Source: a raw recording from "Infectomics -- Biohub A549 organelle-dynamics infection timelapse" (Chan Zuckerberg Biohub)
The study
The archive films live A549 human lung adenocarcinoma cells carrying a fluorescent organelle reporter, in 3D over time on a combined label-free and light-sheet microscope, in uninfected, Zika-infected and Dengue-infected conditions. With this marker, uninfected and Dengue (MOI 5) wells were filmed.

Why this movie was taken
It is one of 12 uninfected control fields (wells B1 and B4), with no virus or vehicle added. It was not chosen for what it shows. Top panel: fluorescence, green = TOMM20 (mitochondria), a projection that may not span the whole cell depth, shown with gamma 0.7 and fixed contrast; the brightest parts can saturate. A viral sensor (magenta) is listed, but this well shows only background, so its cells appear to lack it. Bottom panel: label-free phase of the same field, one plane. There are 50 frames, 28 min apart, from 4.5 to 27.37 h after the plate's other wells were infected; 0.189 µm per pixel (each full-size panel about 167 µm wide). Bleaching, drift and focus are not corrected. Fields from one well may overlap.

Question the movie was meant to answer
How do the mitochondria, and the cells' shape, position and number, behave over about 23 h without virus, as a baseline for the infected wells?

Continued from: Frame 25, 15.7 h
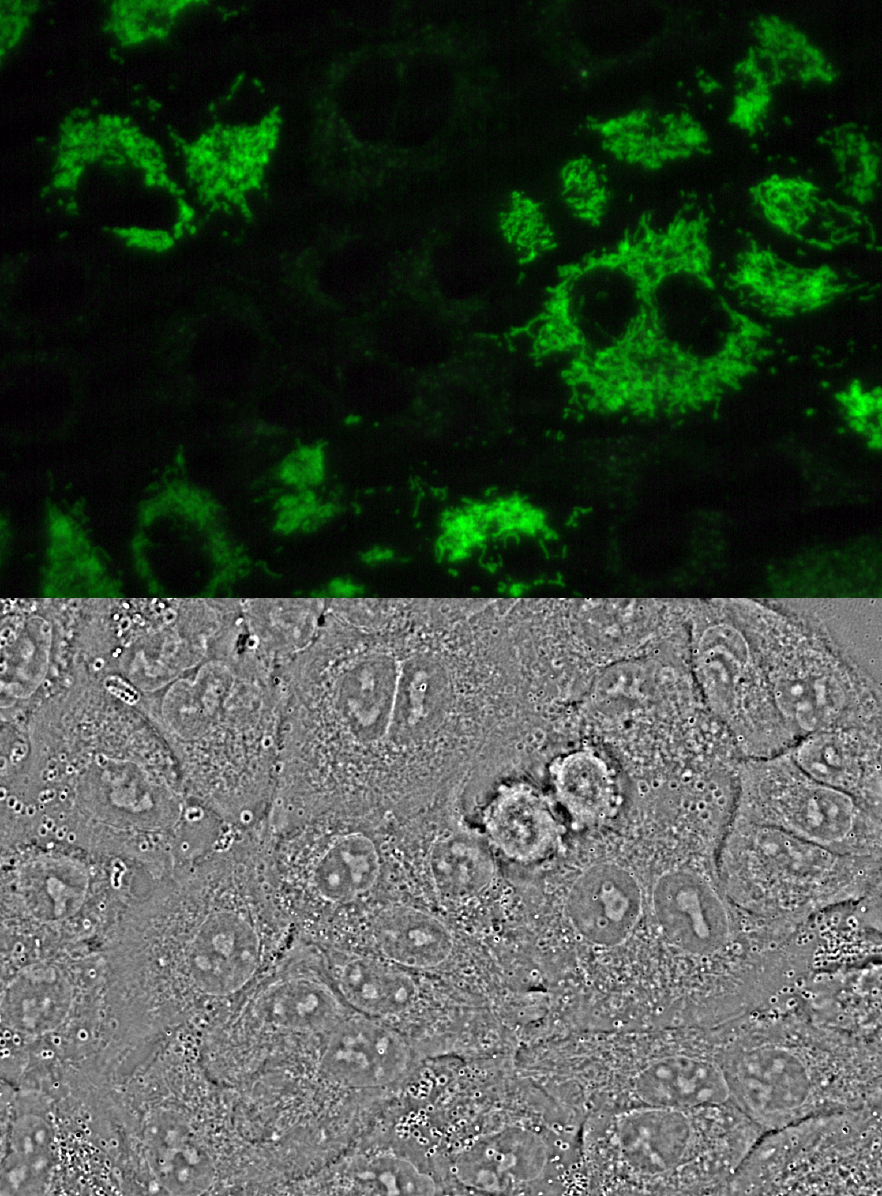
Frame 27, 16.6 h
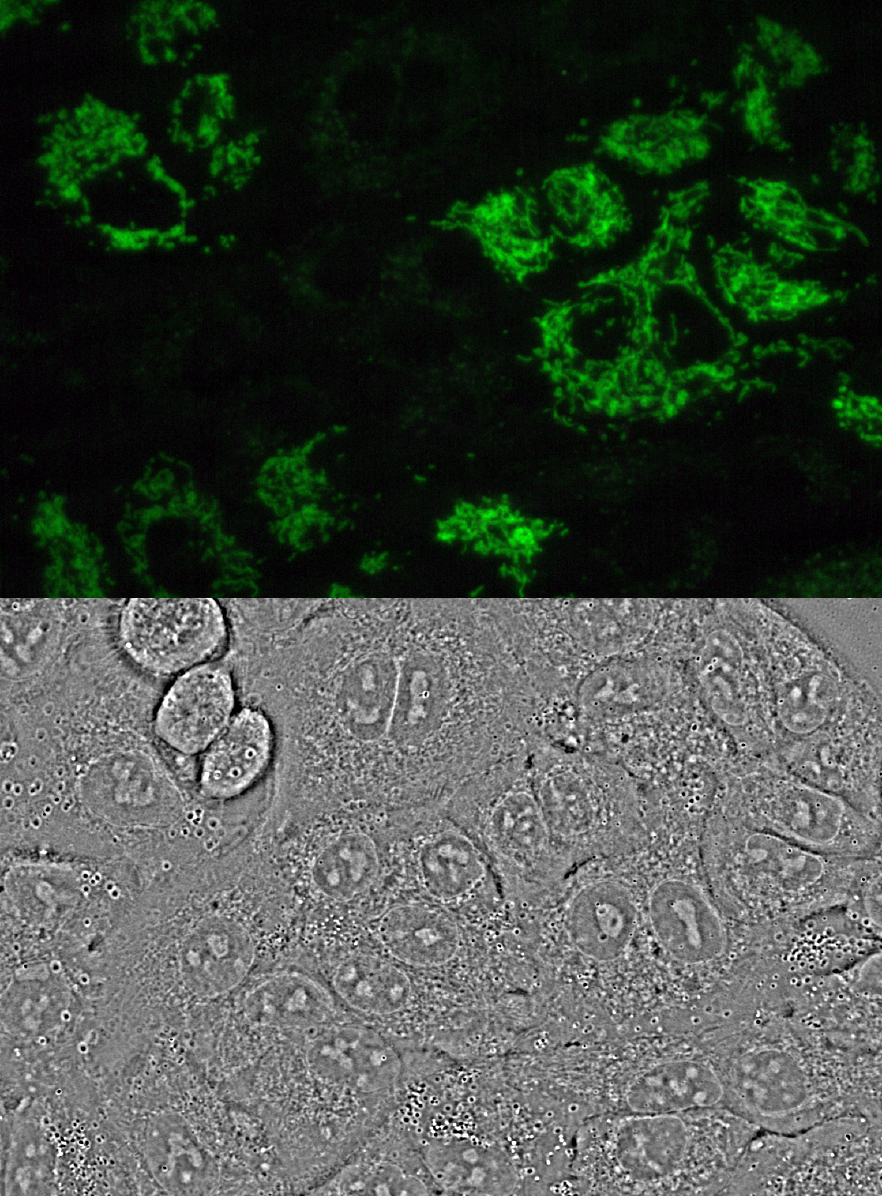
A sixth TOMM20-positive cell divides, in the left part of the sheet beside the vacuole-rich cell. It is flat at 15.7 h with a dense mitochondrial network, a smooth sphere by 16.2 h and two pressed-together daughters by 16.6 h. Short mitochondria surround a clearing in the sphere, and both daughters inherit a set, although their height prevents a test of equal sharing. The TOMM20-positive cell above it has also rounded by 16.6 h, its mitochondria now small and scattered, so it is probably in mitosis. The two could be related cells cycling together, or this could be chance.

The fifth division's daughters are flat with re-formed nuclei by 16.2 h, and longer mitochondria curve around those nuclei, consistent with post-mitotic fusion plus unpacking. As they spread, the binucleate cell's mitochondrial lobe beside them narrows to a strand, suggesting that they reclaim the space it had briefly filled. Its remaining network loosens into separate threads, probably through spreading or transport, though sharper focus could contribute.

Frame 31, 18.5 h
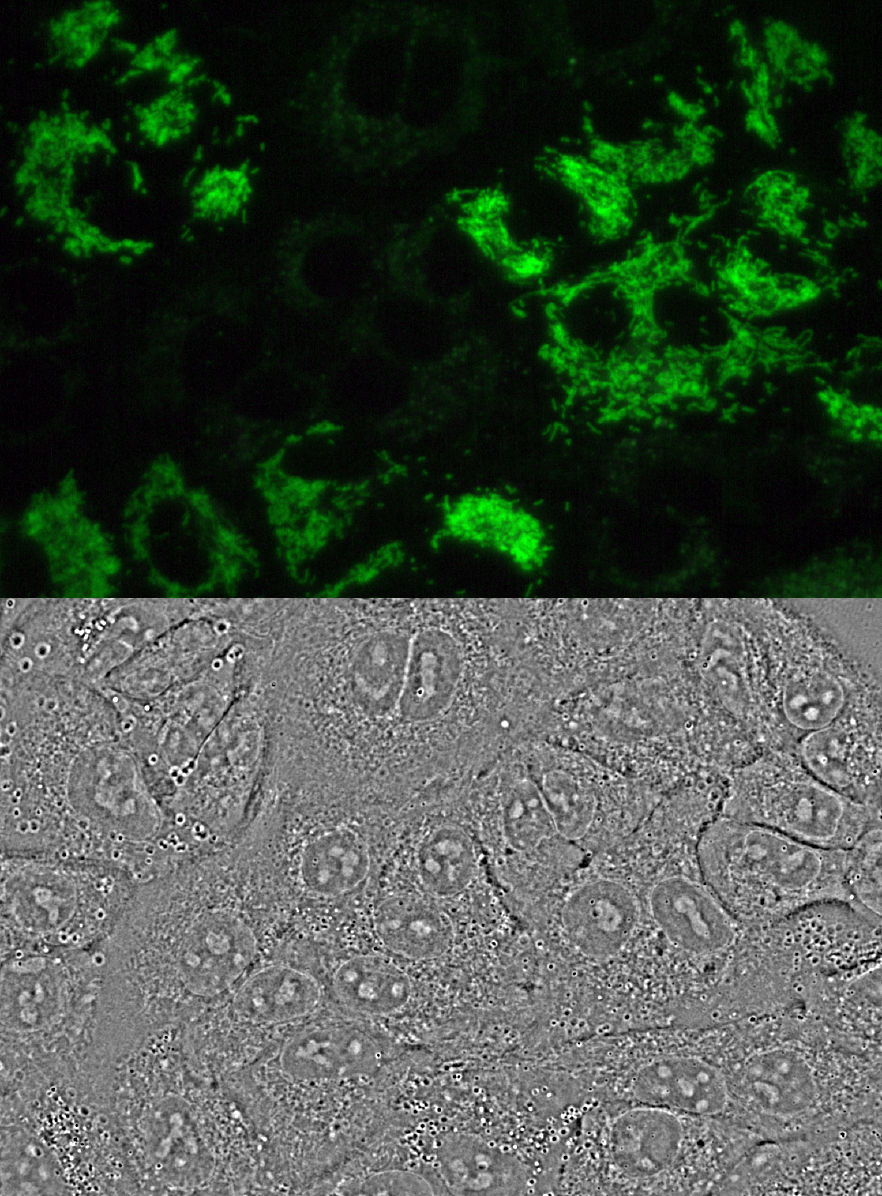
The suspected mitosis is confirmed: the rounded TOMM20-positive cell above the sixth division splits by 17.1 h, the seventh TOMM20-positive division seen. By 17.6 h all four daughters of the two divisions have flattened against one another, and each keeps a compact mitochondrial cluster. Their similar timing remains consistent with related lineages but does not establish kinship.

The fifth division's daughters now polarize their mitochondria. Networks that surrounded their nuclei gather into crescents on opposite outer sides, leaving the two nuclei close together. Microtubule organization probably guides this, though nuclear repositioning could contribute.

The binucleate cell thins the strand beside those daughters and, from 17.6 h, builds a denser lobe on its other side, suggesting transport or spreading rather than network breakdown. The vacuole-rich cell's mitochondrial ring opens beside the new daughters, perhaps because they compress it; its nucleus stays intact. Faint mitochondria around dark nuclei in dim neighbours support low reporter expression, not missing mitochondria.

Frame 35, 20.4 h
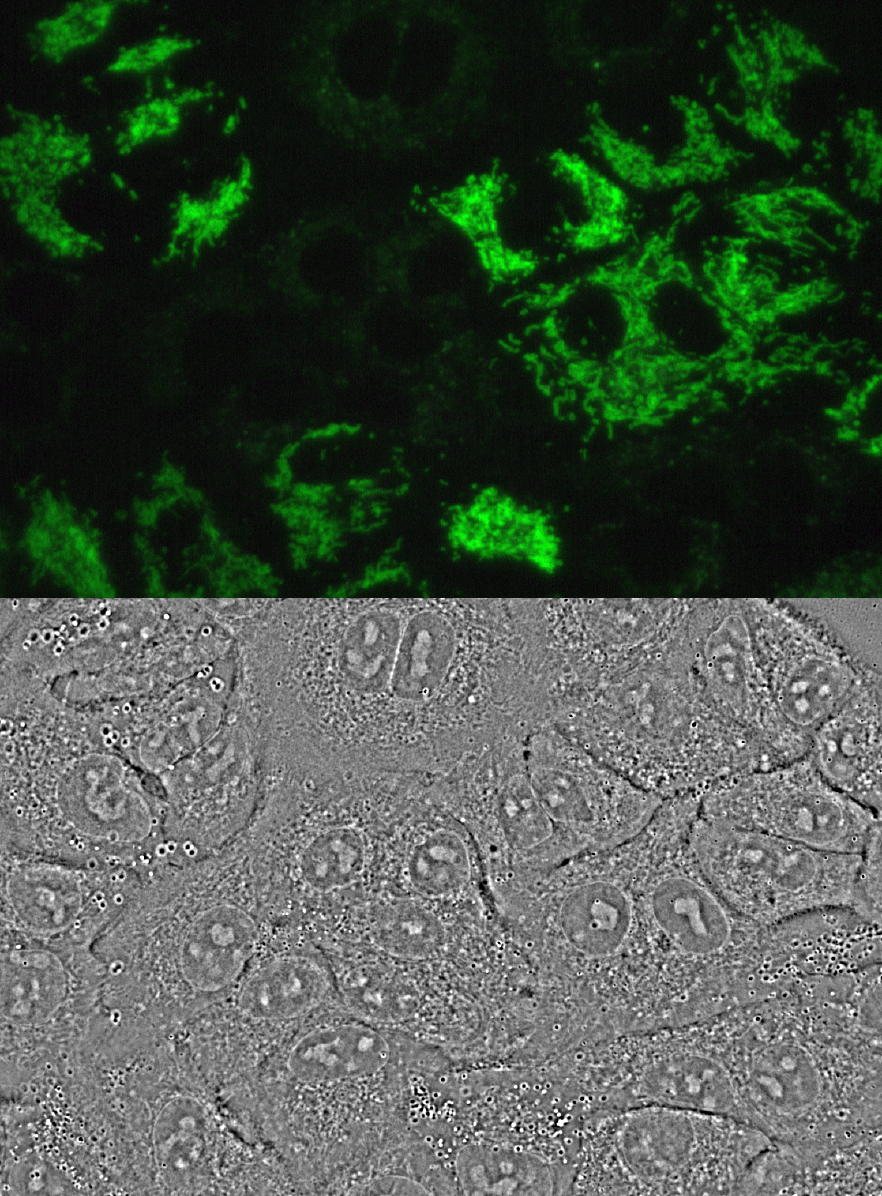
The sheet is in a quiet stretch: no cell rounds or divides here, and its nuclei keep clear outlines and nucleoli. Counting reporter-dark cells, about eleven divisions were seen between 6.4 and 17.1 h, roughly one an hour. More than three quiet hours since then is a long pause at that pace, yet chance can still produce it, and nothing in the nuclei points to cell-cycle arrest.

Interphase cells instead rearrange their mitochondria. Next to the binucleate cell, toward the free edge, one of the first division's daughters opens a compact cluster at 19.0 h and by 19.9 h has a lens-shaped cage of long, roughly parallel threads around its nucleus. It carried a similar open network at 16.6 h before compacting, so it is moving back and forth between states. Microtubule-guided transport plus cell flattening could do this within about an hour; fusion may contribute, but the threads could have been packed inside the cluster.

The fifth division's daughters keep their mitochondria in opposite crescents throughout this interval. The binucleate cell holds a steady mitochondrial bridge between its nuclei while its outer threads shift. At the left, the vacuole-rich cell's network stays open on the side facing the recent daughters, whose compact clusters begin to elongate as they spread.

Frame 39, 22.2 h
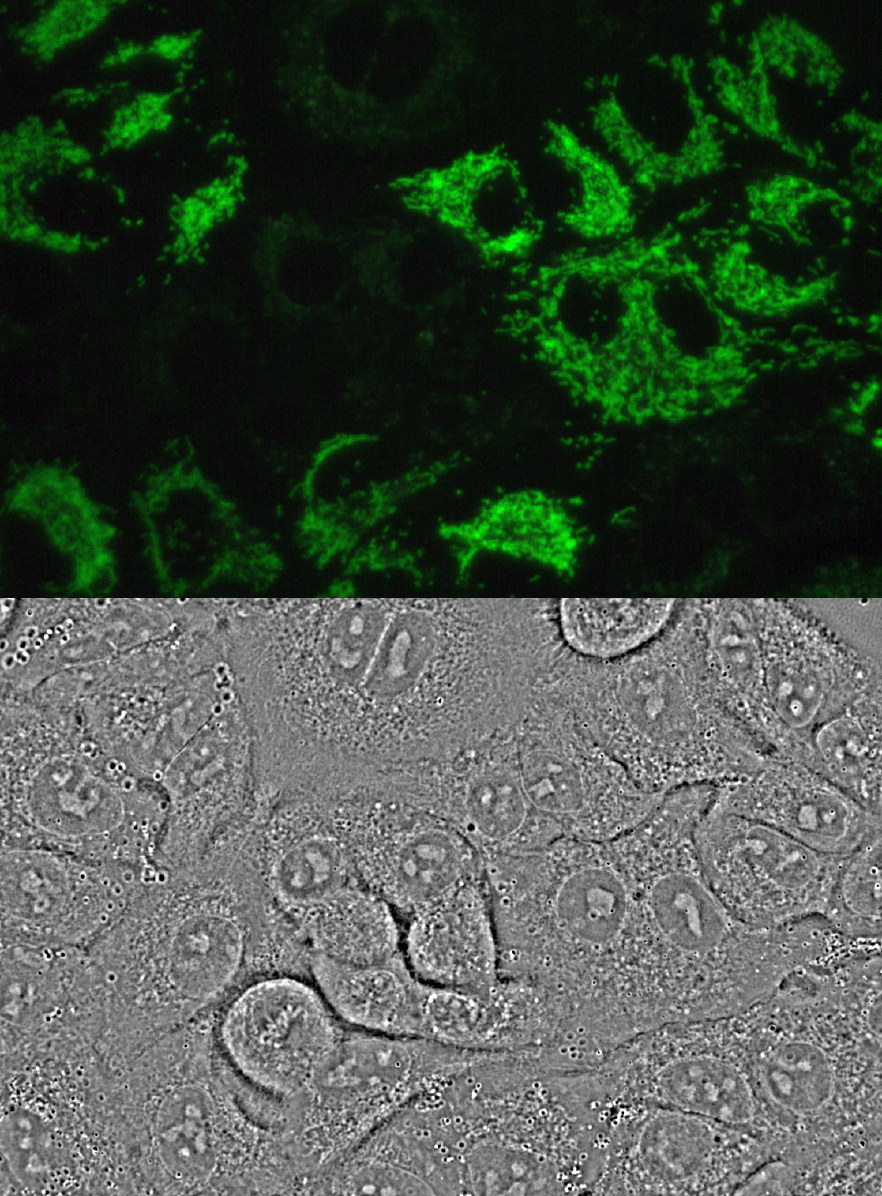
The lull ends in a burst of mitosis among reporter-dark cells, confirming that it was not cell-cycle arrest. Three neighbours in the middle of the sheet enter one after another: the first is a sphere at 21.3 h and a pair by 21.8 h, when the second has rounded. By 22.2 h the first pair is flattening with nuclei visible, the second has become two granular daughters, and the third is a sphere whose central dense, irregular material is probably condensed chromosomes. A fourth, at the top, has also rounded, anchored by retraction fibres, so it is probably in mitosis. Shared ancestry could explain the clustering, but so could chance; weak TOMM20 signal hides how their mitochondria are divided.

One of the fifth division's daughters extends its crescent into a ring around its nucleus, so the opposed crescents are a reversible arrangement. The thread-cage cell draws its mitochondria toward one side, while the binucleate cell keeps its bridge and gathers threads beneath both nuclei, probably through microtubule transport.

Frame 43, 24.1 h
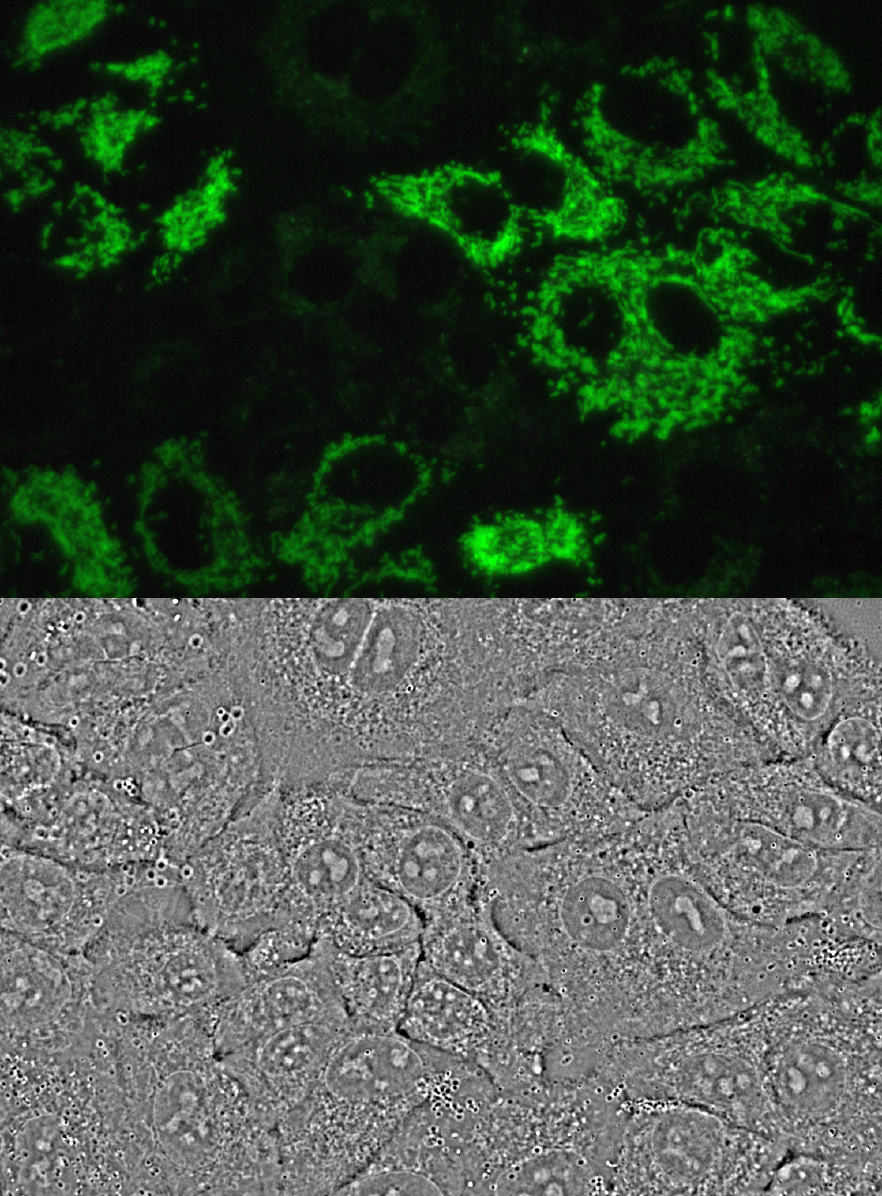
The vacuole-rich cell at the left divides, the eighth TOMM20-positive division in full view, so neither its early granular, retracted state nor the coarse mitochondria it has carried since the start was a prelude to death or a bar to cycling. It is still flat at 22.7 h, a sphere with dim, scattered mitochondria at 23.2 h and two round daughters by 23.6 h. By 24.1 h they are flattening, each with a mitochondrial cluster, consistent with dispersal and shared inheritance.

The reporter-dark burst widens: the third cell splits by 22.7 h, supporting the reading of its dense material as chromosomes. Its left neighbour, flat at 22.2 h, draws in by 22.7 h, divides by 23.2 h and has flat daughters by 24.1 h. The rounded cell at the top is gone by 22.7 h, but its division was not visible.

Below this group, one cell's mitochondrial arc closes into a ring around its nucleus by 24.1 h, perhaps as pressure from the rounded neighbour eases. The binucleate cell keeps its bridge and both nuclei, still without dividing, but its long threads have given way to mostly short, thick rods by 24.1 h. Fission outpacing fusion is the likely cause, since short rods are resolved in reasonable focus.

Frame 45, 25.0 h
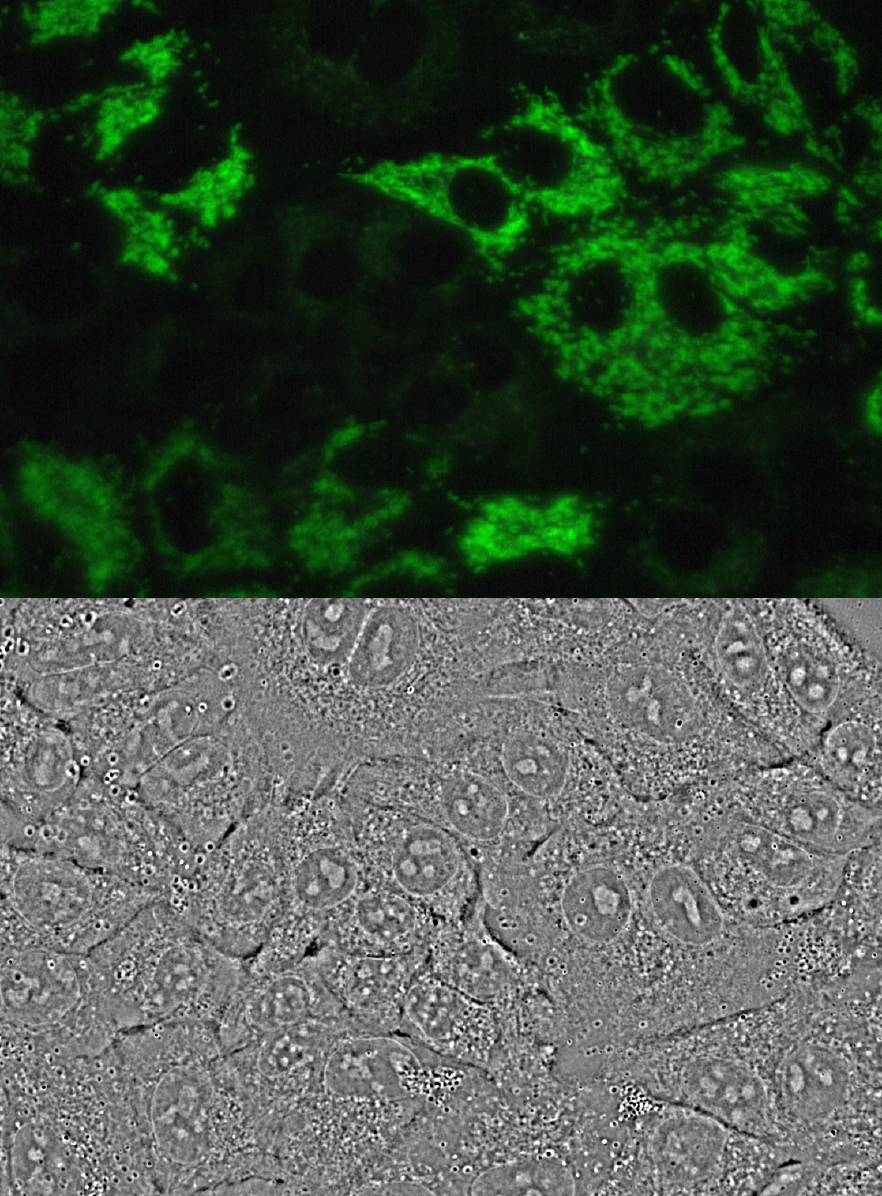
The sheet settles back into interphase: no cell rounds or divides, and the recent daughters are rebuilding their place among their neighbours. The reporter-dark progeny in the middle stay flat, and several nuclei hold multiple small nucleoli, as expected early in G1 before nucleoli merge. The dark grooves between these cells soften and the smooth lamella to their left fills with granular cytoplasm, which fits continued spreading and renewed contacts.

At the left, the TOMM20-positive clusters become more compact, and two lower ones draw closer together, probably through cell movement and nuclear repositioning as well as mitochondrial transport.

The ring around one lower cell's nucleus persists at 24.6 h but looks open on one side by 25.0 h, so its closure was probably transient. All mitochondria blur at 25.0 h, suggesting a focus shift, so thin strands may be hidden and the denser look of the networks is not evidence of fusion. The binucleate cell keeps its mitochondrial bridge and both nuclei.

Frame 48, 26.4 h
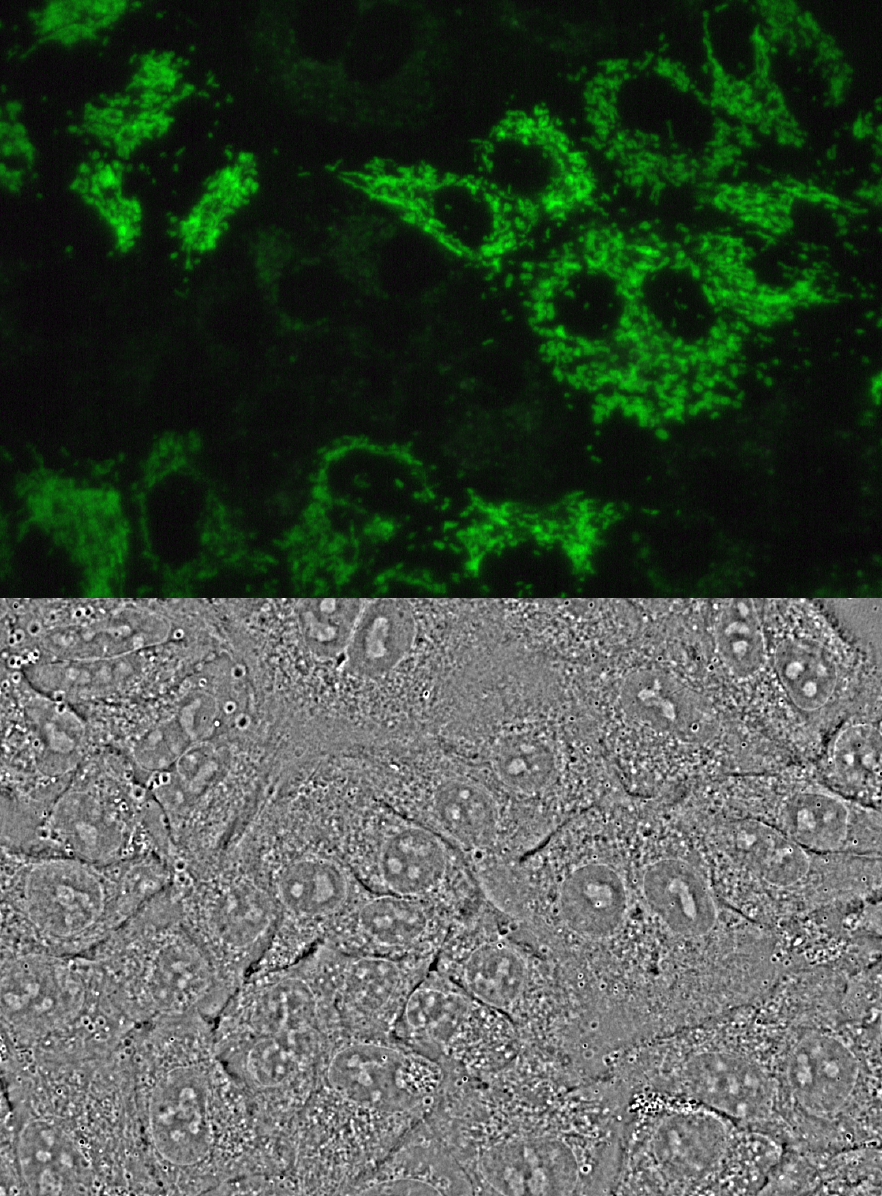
The sheet stays in interphase, with nuclei and nucleoli intact and no cell rounding, while mitochondria keep rearranging. As focus recovers, the binucleate cell is seen to keep the short, separate rods it already had at 24.1 h, and some look hollow, as swollen or ring-shaped mitochondria would with an outer-membrane label. With no mitosis under way, fission outpacing fusion is the likely cause, through ordinary remodelling or mild stress from crowding or repeated illumination. The mitochondria remain spread around both nuclei and the bridge persists, so nothing suggests collapse or death. Some neighbours also show short rods at 26.4 h, and other uninfected fields show shorter mitochondria late in filming too, so this is not peculiar to the binucleate cell.

Below it, a compact mitochondrial block opens from 25.5 h into an arch over a nucleus, probably as that nucleus shifts and pushes organelles aside. The lower cell's mitochondrial arch is clear again by 26.0 h, so the opening at 25.0 h was partly blur or brief. At the left, the two lower clusters touch at 25.5 h, then separate, reversing their approach as those daughters keep shifting.

